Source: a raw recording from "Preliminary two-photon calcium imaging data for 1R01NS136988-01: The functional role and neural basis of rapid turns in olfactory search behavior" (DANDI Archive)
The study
In the Drosophila central complex, GLNO neurons carry self-motion information through the paired noduli to the EPG compass neurons, which track heading. The authors image left and right GLNO neurons in tethered flying flies during mechanical or visual stimulation simulating rotation at different speeds, to ask how mechanosensation helps estimate self-rotation in rapid flight turns (saccades).

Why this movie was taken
It is one of many sessions, not chosen for its content; this one used visual yaw motion. Female, 3 days old, UAS-GCaMP7f;UAS-tdTomato x Gal4-R76E11. Left panel: GCaMP7f, brighter with calcium. Right panel: tdTomato, activity-independent reference, same field. Channels were assigned from their dynamics because the file's labels appear swapped. The two noduli lie one above the other; which is the fly's left is unknown, and the picture may be rotated or mirrored. The clip runs 0 to 59.67 s, 157 frames about 0.38 s apart, each averaging 6 raw frames (1904-2845 of 3104, 15.7 Hz), so faster changes are blurred. Background subtracted, lightly smoothed, fixed contrast per panel, no motion or bleaching correction. Scale, stimulus times and wing movements are not given.

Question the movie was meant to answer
Does GLNO calcium in each nodulus change during a visual yaw session, when, and how do the two sides compare, relative to the tdTomato reference?

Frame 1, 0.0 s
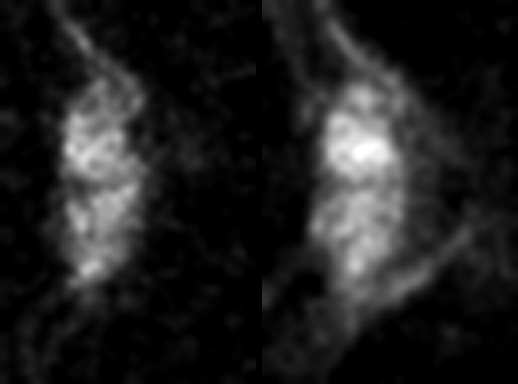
GLNO neurons carry self-motion signals into the noduli, a pair of small central-complex neuropils on either side of the midline. From other work, their inputs lie in the lateral accessory lobe and gall and each cell serves the nodulus on its own side (PMC6283239). Their nodulus terminals contact PEN neurons (PMC9477501), which shift the EPG heading bump around the ellipsoid body (PMC5440168). Left and right GLNO populations that differ in activity could therefore tell the compass which way, and how fast, the fly is turning. Here visual yaw motion probes that arrangement. GCaMP7f reports calcium in the arbors, a slow proxy for firing and presynaptic drive, while tdTomato reports how much labelled membrane is in focus.

At the start both noduli show measurable calcium signal and neither dominates: their arbors are patchy and of similar GCaMP brightness, the upper slightly brighter, with a darker gap between them. The upper nodulus is clearly brighter in tdTomato, so its small GCaMP lead probably reflects more labelled arbor or better focus rather than stronger activity. A neurite carrying both signals joins the upper nodulus, and a much fainter strand leaves the lower one on the same flank, as its mirror counterpart should. The process on the lower nodulus's other flank is distinct in tdTomato but nearly absent in GCaMP, so it is probably not this population's input neurite. A single frame cannot separate resting indicator fluorescence from tonic firing, so this is only a provisional baseline, with stimulus state unknown.

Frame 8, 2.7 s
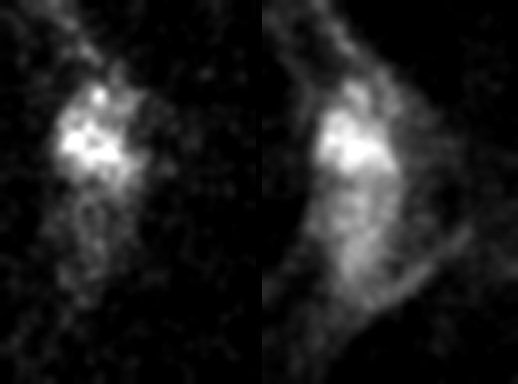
The two GLNO populations now move in opposite directions, as expected if they carry a signed rotation signal. By 0.8 s calcium has dropped in the upper nodulus while the lower stays lit. By 1.5 s the upper leads, the two are nearly level again at 2.3 s, and by 2.7 s the upper arbor is at its brightest so far while the lower has faded to a faint remnant. tdTomato keeps both noduli visible throughout. A slight tissue shift and mild lower-side dimming at 2.7 s are too small to explain this split.

Because each nodulus fell below its starting level, the opening signal probably included tonic activity, not just resting indicator fluorescence. Excitation of one side with loss of drive or inhibition of the other would produce this seesaw. Reversals within about a second could follow visual yaw or the fly's own turning attempts; without stimulus or wing records, neither can be assigned.

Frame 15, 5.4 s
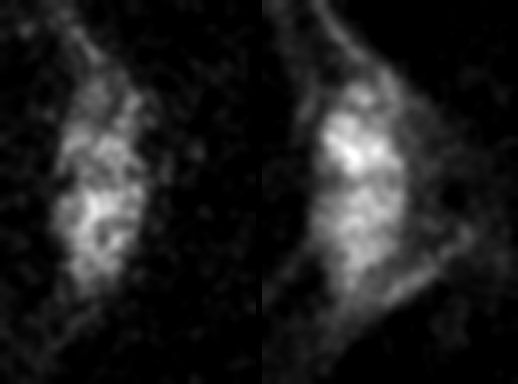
The GLNO balance swings back toward the lower nodulus, this time as a graded handover. The upper arbor holds near its peak calcium through 4.2 s, although the lower one has already partly recovered by 3.4 s and stays at that intermediate level. Only after 4.2 s does the upper decline, through 4.6 and 5.0 s, as the lower climbs again, and by 5.4 s the lower leads. At 5.0 s the upper is still somewhat brighter, but relative to tdTomato the two are about level. tdTomato shifts slightly toward the lower nodulus at the end, but the upper stays brighter in it, so focus cannot explain the reversal.

Because the lower side is partly active for about a second while the upper is still at its peak, the two are not strictly mutually exclusive. Suppression of the lower population may lift before drive to the upper wanes, and slow GCaMP decay probably stretches the later overlap. Downstream, PEN neurons would receive a shrinking, then reversed, left-right difference. This could mean a rotation slowing and changing direction, or a return past balance; the frames cannot say which.

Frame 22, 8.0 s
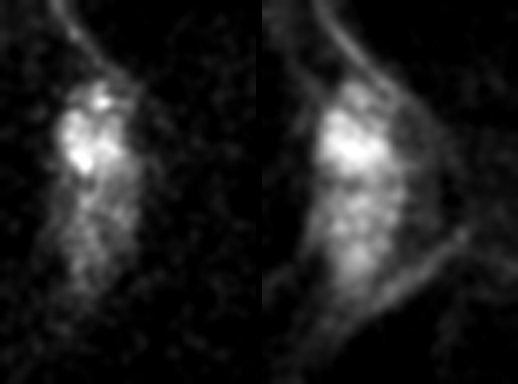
The GLNO populations hold a lower-side bias for about two seconds, then reverse it abruptly. From 5.4 to 7.3 s calcium stays high in the lower nodulus while the upper arbor sinks to a faint haze, already low by 6.1 s. Between 7.3 and 7.6 s the upper rekindles from a patch near the gap and takes the lead, and by 8.0 s it is strongly lit while the lower has dimmed but not emptied. tdTomato brightens only slightly in the upper nodulus, far too little to produce this flip.

The switch within about one frame contrasts with the earlier two-second handover, so these neurons can carry both graded and step-like changes in rotation signal. A sudden visual reversal or an attempted saccade could cause it. The neurite beside the upper nodulus also gains GCaMP signal, whereas its tdTomato changes little, so excitation probably involves the incoming neurites and not just local terminals. The lower side's residue may be indicator decay or remaining tonic activity.

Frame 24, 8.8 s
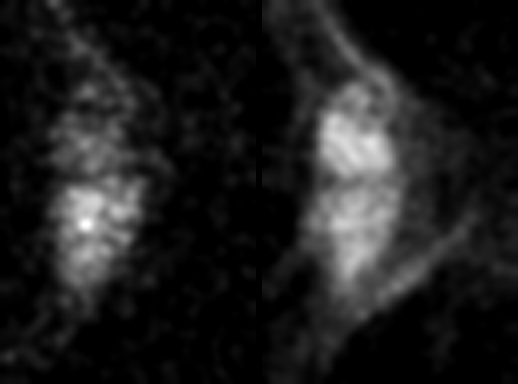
The upper GLNO population's lead proves brief: within about 0.8 s the balance returns to the lower side, so the step at 7.6 s was a transient of roughly a second interrupting a lower-side bias. Calcium in the upper arbor drops sharply between 8.0 and 8.4 s while the lower recovers to near parity, and by 8.8 s the upper is dim and the lower clearly leads, with one hot spot. The neurite beside the upper nodulus loses GCaMP signal too. tdTomato dims in the upper nodulus and rises a little in the lower, each far less than GCaMP, so neither a focus change nor leakage of GCaMP light into that channel can produce the swing.

The lower side's rise requires renewed drive or release from inhibition, not just decay on the other side. Because GCaMP signal can fall this fast, indicator decay alone probably does not explain the earlier two-second handover; its drive likely changed gradually. A saccade-like turn attempt or short visual reversal would fit this pulse, but neither is recorded here.

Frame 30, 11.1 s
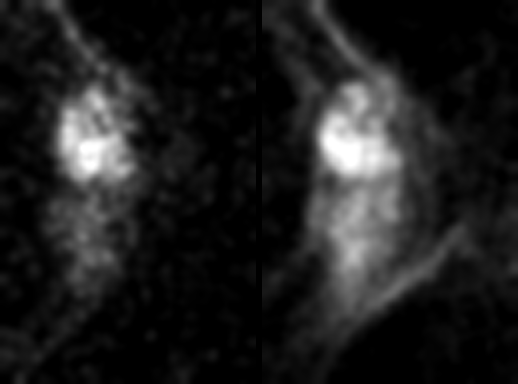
The GLNO populations hold the lower-side bias for another second and a half, then hand the lead back to the upper side. Calcium in the upper arbor bottoms out near 9.6 s and recovers slightly by 10.3 s. It jumps ahead at 10.7 s, while the lower nodulus is still moderately lit, and by 11.1 s the upper is strongly active and the lower faint. Excitation of the upper side therefore seems to lead most of the lower side's loss, although indicator decay could add to that lag. The neurite beside the upper nodulus brightens too, but mainly at 11.1 s, after the arbor has jumped, so its calcium shows that the whole cell is engaged without showing where excitation began.

tdTomato also rises in the upper nodulus and dims somewhat in the lower, but far less than GCaMP. Because this repeats the direction of earlier swings, GCaMP light leaking into the reference channel is now a more likely cause than focus. Leakage would make a ratio understate the seesaw. A rotation reversal is plausible, but its source remains unassigned.

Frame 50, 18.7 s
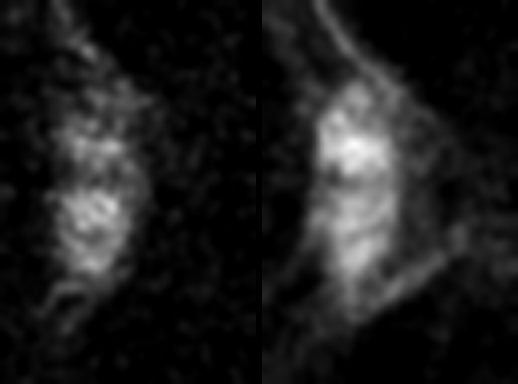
The GLNO populations keep an upper-side bias for more than seven seconds, with its strength varying. From the strong upper lead at 11.1 s, the two approach parity at 12.2 to 12.6 s as the lower nodulus recovers. By 13.0 to 13.4 s the upper arbor is strongly ahead again, nearly twice the lower. From then to 18.0 s both sides stay lit with the upper ahead in every frame, often by half or less. Because tdTomato is also brighter in the upper nodulus, the true bias is smaller than it looks, and near zero at 12.2 s. Concurrent activity would give PEN neurons a weaker left-right difference than the earlier extremes, as for a slower rotation in one direction.

Between 18.0 and 18.7 s the balance tips to the lower side: the upper arbor loses nearly half its GCaMP signal while the lower brightens by about a quarter. tdTomato shifts the same way but less, so focus or leakage contributes without explaining the reversal. Renewed rotation drive is plausible, but whether visual or self-generated is unknown.

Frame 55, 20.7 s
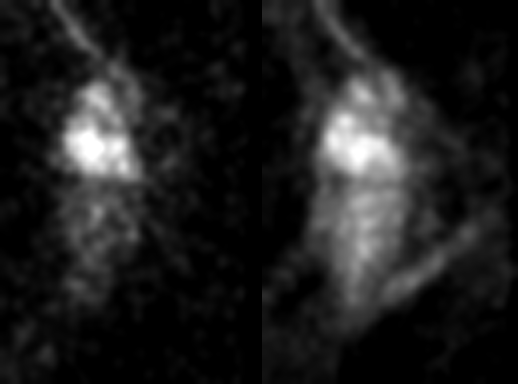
The GLNO populations reverse their bias in two phases: a graded return to balance, then a step to the upper side. Calcium in the upper arbor is lowest at 19.1 s, then climbs to near parity by 19.9 s while the lower nodulus stays lit. The upper side takes a small lead at 20.3 s as the lower begins to fade. By 20.7 s the upper has jumped to strong activity and the lower is faint. The balanced state can therefore be a waypoint between opposite biases as well as a resting level.

The first phase looks like drive returning to the upper population before the lower loses its own. The final step pairs that drive with suppression or loss of input on the other side. The neurite beside the upper nodulus is still dim at 19.9 s and brightens clearly only with the step at 20.7 s, so its calcium follows the arbor rather than announcing the incoming drive. tdTomato shifts the same way at 20.7 s, but much less. A rotation signal slowing, reversing and then strengthening would fit, whether visual or self-generated.

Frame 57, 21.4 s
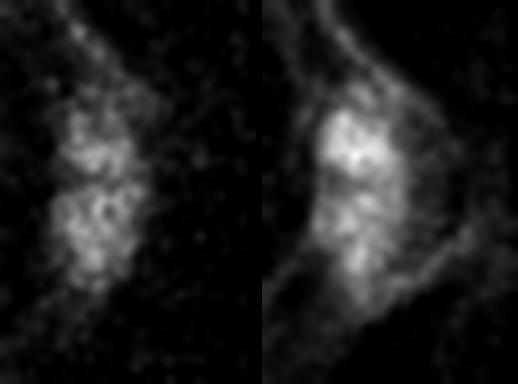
The upper GLNO population's strong bias ends as a short pulse, and the pair passes back through balance. Calcium in the upper arbor is still high at 21.0 s, when the lower nodulus has recovered only slightly. By 21.4 s the upper has fallen sharply to a moderate level and the lower has risen to slightly exceed it. Because tdTomato remains brighter in the upper nodulus, the lower side is further ahead per labelled membrane. tdTomato evens out a little between the sides, but much less than GCaMP. One frame cannot show whether the pair will settle here.

Drive to the upper population has probably dropped abruptly while the lower regains its input or escapes inhibition. The neurite beside the upper nodulus does not dim yet, so its calcium outlasts the arbor's and does not report this drop in drive. The strong phase lasted under a second, like the pulse near 8 s, so a brief turn signal now fits better than the sustained strengthening I suggested at 20.7 s. The two pulses peak about 13 s apart and each interrupts a lower-side bias, a first hint of a repeating drive. Its source, visual or self-generated, remains unknown.

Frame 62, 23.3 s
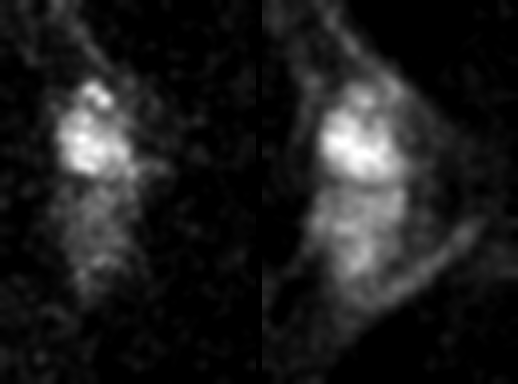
The GLNO populations hold a lower-side bias for about a second and a half, then step back to the upper side, so the near-balance at 21.4 s was a waypoint. By 21.8 s calcium in the upper arbor has collapsed to a haze while the lower brightens, and this holds through 22.6 s. The upper rises only a little by 23.0 s, with the lower still active, before jumping to strong activity at 23.3 s as the lower dims.

Unlike the reversal ending at 20.7 s, this one has almost no ramp, so an abrupt change of drive fits it better than a slow build-up. The order of events is becoming familiar. A lower-side bias, a short upper pulse, another lower-side bias and a step to the upper side occurred between 5 and 11 s, and the same sequence has now run from 18 to 23 s. The two final steps are about 12.5 s apart. A repeating visual stimulus would produce this, as would turn attempts locked to one.

tdTomato rises in the upper nodulus at the step, but much less than GCaMP. The neurite beside it has not yet brightened at 23.3 s, so its calcium again does not lead the arbor's.

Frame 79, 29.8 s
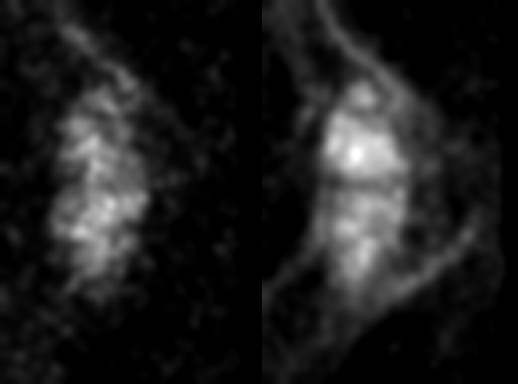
The GLNO populations now hold an upper-side bias for more than six seconds, longer than the short upper pulses, before stepping to a lower-side lead. Calcium is high in the upper arbor at 23.3 to 23.7 s, but at 24.9 to 25.2 s the lower nodulus recovers until the two are nearly co-active, about level per labelled membrane. The upper then draws ahead again and is strongest, with the lower weak, from 26.8 to 29.5 s. Between 29.5 and 29.8 s the upper drops by a third and the lower rises by half, taking a slight lead in a single frame. Because tdTomato still favours the upper nodulus, the lower side is further ahead per labelled membrane.

Sustained but uneven drive to the upper population could signal a longer rotation in one direction, visual or attempted. Its end again combines lost drive on one side with gain on the other. The episode resembles the upper-side bias from 10.7 to 18.0 s in length and in its dip toward parity about two seconds after onset. This strengthens the case for a drive repeating every 12 to 13 s. The neurite beside the upper nodulus falls only modestly as the arbor drops at 29.8 s, as expected if its calcium changes more slowly.

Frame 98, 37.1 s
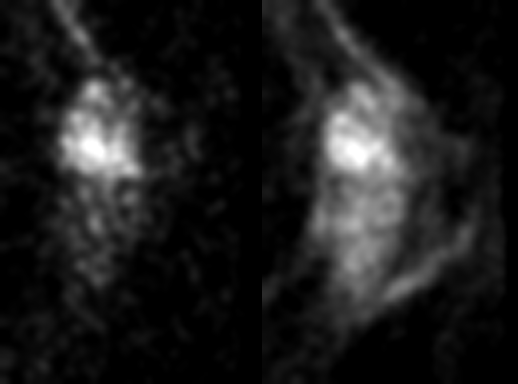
The GLNO populations repeat their earlier sequence of reversals for a third time. From near balance at 29.8 s, the upper arbor loses nearly all its calcium signal by 31.0 s while the lower stays active through 32.5 s. A brief upper pulse at 33.3 to 33.7 s interrupts this, with the lower still partly lit. The lower then dominates from 34.0 to 35.6 s. The two are nearly level at 36.0 s, and by 37.1 s the upper is strongly active and the lower faint.

The upper side retakes its lead at about 36 s, nearly 13 s after the corresponding step at 23.1 s, and the short pulse has also returned on schedule. A periodic drive, most simply a repeating visual stimulus, now explains these reversals better than irregular spontaneous turns, although turning responses locked to that stimulus would look the same. The balance at 36.0 s is dimmer than at 29.8 s, but tdTomato is also dimmer, so this is weak evidence for shared drive.

tdTomato stays bright in the upper nodulus when its GCaMP collapses, so focus cannot explain the loss, and its modest fall is about what leakage would give. The neurite beside it broadly follows that arbor.

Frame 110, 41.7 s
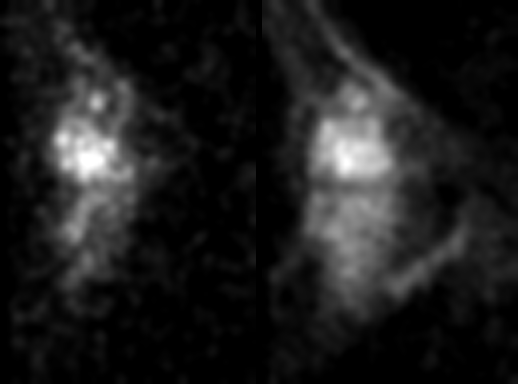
The GLNO populations keep an upper-side bias through most of this interval, broken by one dip to balance lasting about a second. Calcium stays high in the upper arbor through 38.6 s while the lower remains weak. From 39.0 to 39.8 s the upper falls steadily and the lower rises until they match. The upper leads strongly again at 40.2 s and stays strong to 41.7 s, with the lower only partly lit. tdTomato favours the upper nodulus throughout, so the lower side was ahead per labelled membrane late in the dip, and focus cannot explain it.

Drive to the upper population probably lapsed while the lower gained input or escaped inhibition, as in a pause or short counter-turn signal. No fuller reversal occurs. The return is a step within one frame, whereas the lapse is graded, so loss and return of drive need not be mirror images. The dip interrupts a long upper-side episode, as near-parity did at 25 s, although it comes later after onset.

The neurite beside the upper nodulus stays visible in GCaMP during the dip, consistent with its slower calcium. It weakens at 40.9 to 41.7 s, but its tdTomato falls too as the tissue shifts, so that loss is not physiological evidence.

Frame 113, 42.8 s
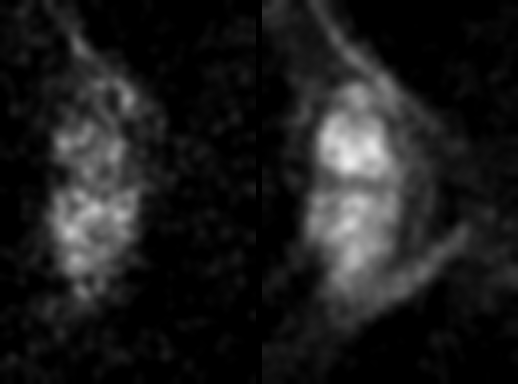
The GLNO populations hand their bias from the upper to the lower side in a graded step of about a second, with loss on one side and gain on the other running together. By 42.1 s calcium in the upper arbor has slipped slightly and the lower has gained by a similar amount. Most of the exchange falls in the next frame: the lower takes the lead at 42.5 s, and by 42.8 s the upper has dimmed further but keeps a moderate, patchy signal. At this sampling neither side clearly starts the reversal, so a common signed input acting on both populations fits, as does rapid inhibition between them. PEN neurons would receive a modest reversed difference, as from a weak or slow counter-rotation, visual or attempted. This handover comes about 12.5 s after the one at 29.8 s, keeping the repeating schedule.

tdTomato recovers in the lower nodulus after a tissue shift, so movement may exaggerate the lower side's gain, but the upper's large GCaMP loss exceeds any tdTomato change there. The neurite beside the upper nodulus falls relative to its tdTomato by 42.8 s, so it follows that arbor down here.

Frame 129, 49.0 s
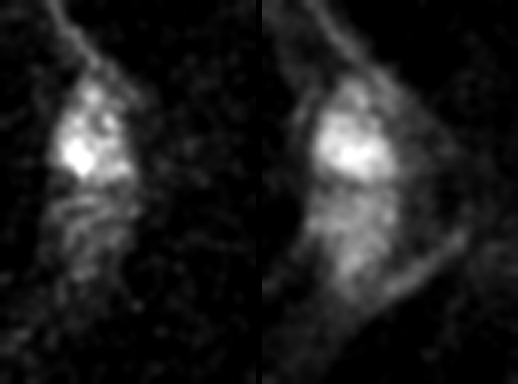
The GLNO populations swing twice toward the upper side, with most of the change carried by the upper population. Its calcium rises between 44.0 and 44.8 s, falls to near balance at 45.9 s, and is almost gone by 47.8 s. The lower arbor stays moderately active through all of this, dimming only modestly from 44.8 to 45.5 s. By 49.0 s the upper is very strongly active, with a hot spot near the gap, and only now is the lower clearly reduced.

A left-right difference can therefore arise mainly from gain or loss of drive on one side, so strict reciprocal inhibition is unlikely. Perhaps only the stronger upper drive at 49.0 s recruits suppression of the lower. The upper's wider range may partly reflect its denser labelling, but tdTomato changes far too little to explain its collapse and return. The neurite beside it fades at 47.8 s and brightens at 49.0 s in GCaMP with a smaller tdTomato gain, so it follows the arbor.

A short upper pulse, a lower-side bias and then a step to strong upper activity make this the fourth run of the same sequence, each about 12 to 13 s after the last. That regularity favours a drive locked to a repeating stimulus, reaching these neurons through vision or through the fly's own turning responses.

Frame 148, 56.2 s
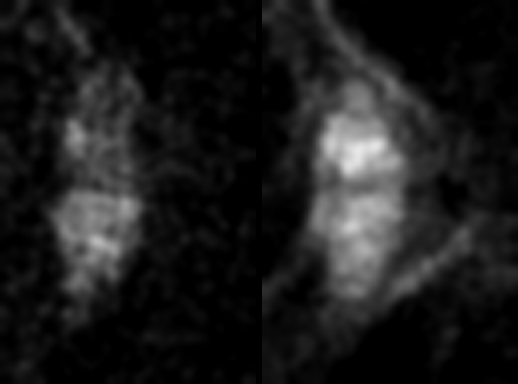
The GLNO populations hold another long upper-side bias, interrupted by one brief near-parity, and then step to a lower-side bias. After 49.0 s the lower arbor recovers and both sides are active together at 49.7 to 50.1 s. The upper surges again at 50.5 s, and the two reach parity only at 51.3 s. By 52.8 s the upper is very strongly active and the lower almost dark, a state that largely persists to 54.3 s. The upper weakens by 55.1 s but keeps a modest lead through 55.8 s, and by 56.2 s the lower leads while the upper keeps only a haze and one small patch.

The strongest upper activity again coincides with a nearly silent lower side, supporting my guess that strong drive recruits suppression of the opposite population. The co-activity at 49.7 s, with the upper almost as strong, shows this is not obligatory. A common rotation input exciting one side while inhibiting the other would look the same. The episode lasts about seven and a half seconds with a dip soon after onset, much like those beginning at 10.7 and 23.1 s. tdTomato becomes more even at 56.2 s but still favours the upper nodulus, so focus cannot explain its loss. The neurite beside it outlasts the brief dip at 51.3 s but has dimmed by 56.2 s, as expected if its calcium is slower than the arbor's.

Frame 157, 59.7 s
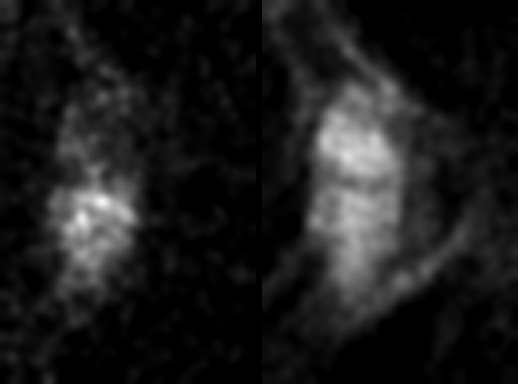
The GLNO populations pass from a lower-side bias through co-activity and a modest upper lead, then swing to a strong lower-side bias. The upper arbor stays faint at 56.6 s, then recovers by 57.4 s while the lower remains active, and both are lit at 58.1 s. The lower dims at 58.5 s, balance returns at 58.9 s, and by 59.7 s the lower is strongly active with hot spots and the upper is nearly dark.

This mirrors the strong upper states, so either population can dominate. An upper lead of under two seconds between two lower-side biases is the step of the sequence that also came near 8, 21, 33.5 and 45 s, although here the lower stays more active through it. A repeating drive therefore still organises the activity, while its effect on each side varies from one cycle to the next.

As GCaMP swings at the end, tdTomato in the lower nodulus hardly changes and in the upper falls only slightly, so neither focus nor leakage can produce the final reversal. The upper neurite follows its arbor here, though its tdTomato also falls in the last frame.

Both sides still respond strongly after a minute, so signed, graded activity persists. Its timing points to the stimulus, but whether by vision directly or through turning responses remains unresolved.

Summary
GLNO neurons bring self-motion signals to the paired noduli. In other work, their terminals contact PEN neurons (PMC9477501), so a left-right activity difference could help shift the compass heading (PMC5440168). Here the two populations began near balance (0.0 s), then repeatedly reversed their calcium bias in a sequence that recurs about every 12.6 s. Each run has a lower-side bias (from about 5.2, 18.3, 29.8, 42.3 and 56.0 s), a brief upper lead (near 8, 21, 33.5, 45 and 58 s) and a return to the lower side. In the four runs seen whole, a long upper-side bias of six to eight seconds follows (from about 10.6, 23.1, 35.9 and 48.4 s). The long upper episodes are uneven, with dips toward parity at 12.6, 25.2, 39.8 and 51.3 s. The movie ends in the fifth run with the lower side dominant at 59.7 s. Some reversals were ramps of a second or two, others steps within about one frame. Opposite changes were the rule but not obligatory.

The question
Largely yes. GLNO calcium changes about three- to fourfold in each nodulus, mostly in opposite directions (correlation about -0.7 with no delay longer than a frame). The upper leads in about 64% of frames, but in only about 53% relative to tdTomato, so much of its advantage is labelling. tdTomato changes far less and still favours the upper nodulus when its calcium collapses, so focus or labelling cannot explain the reversals. It does follow each side's own GCaMP in small proportion, probably mostly by leakage, so ratios understate the swings. Stimulus times are missing, but the repetition points to the stimulus. Four other visual yaw recordings, from three other flies, share a period of 12 to 13 s, and those overlapping in session time rise and fall together. One mechanosensory recording lacks this period. Vision could act directly or through the fly's turning responses; rotation direction, speed and side identity remain unknown.

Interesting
1. The reversal sequence repeats about every 12.6 s and is shared by flies in visual yaw sessions. Confidence: high for the repetition, moderate that the visual stimulus drives it. Test: align to the stimulus record, then present the same sequence with and without wing steering.

2. The two sides are not strictly reciprocal. At 49.7 s both are strongly active, and near 45 s the upper population rises and falls while the lower changes little. One shared signed input plus side-specific drive would fit. Confidence: high for co-activity, low for cause. Test: regress the sum and difference of both sides on wingbeat, turning and stimulus, then silence one side.

3. A process beside the lower nodulus is distinct in tdTomato but nearly absent in GCaMP and follows neither side. A fainter strand, the mirror counterpart of the upper neurite, brightens with the lower arbor. The tdTomato-rich process is therefore probably another labelled cell, not the lower GLNO input. Confidence: high for the mismatch, moderate for its meaning. Test: label single cells and trace each process.

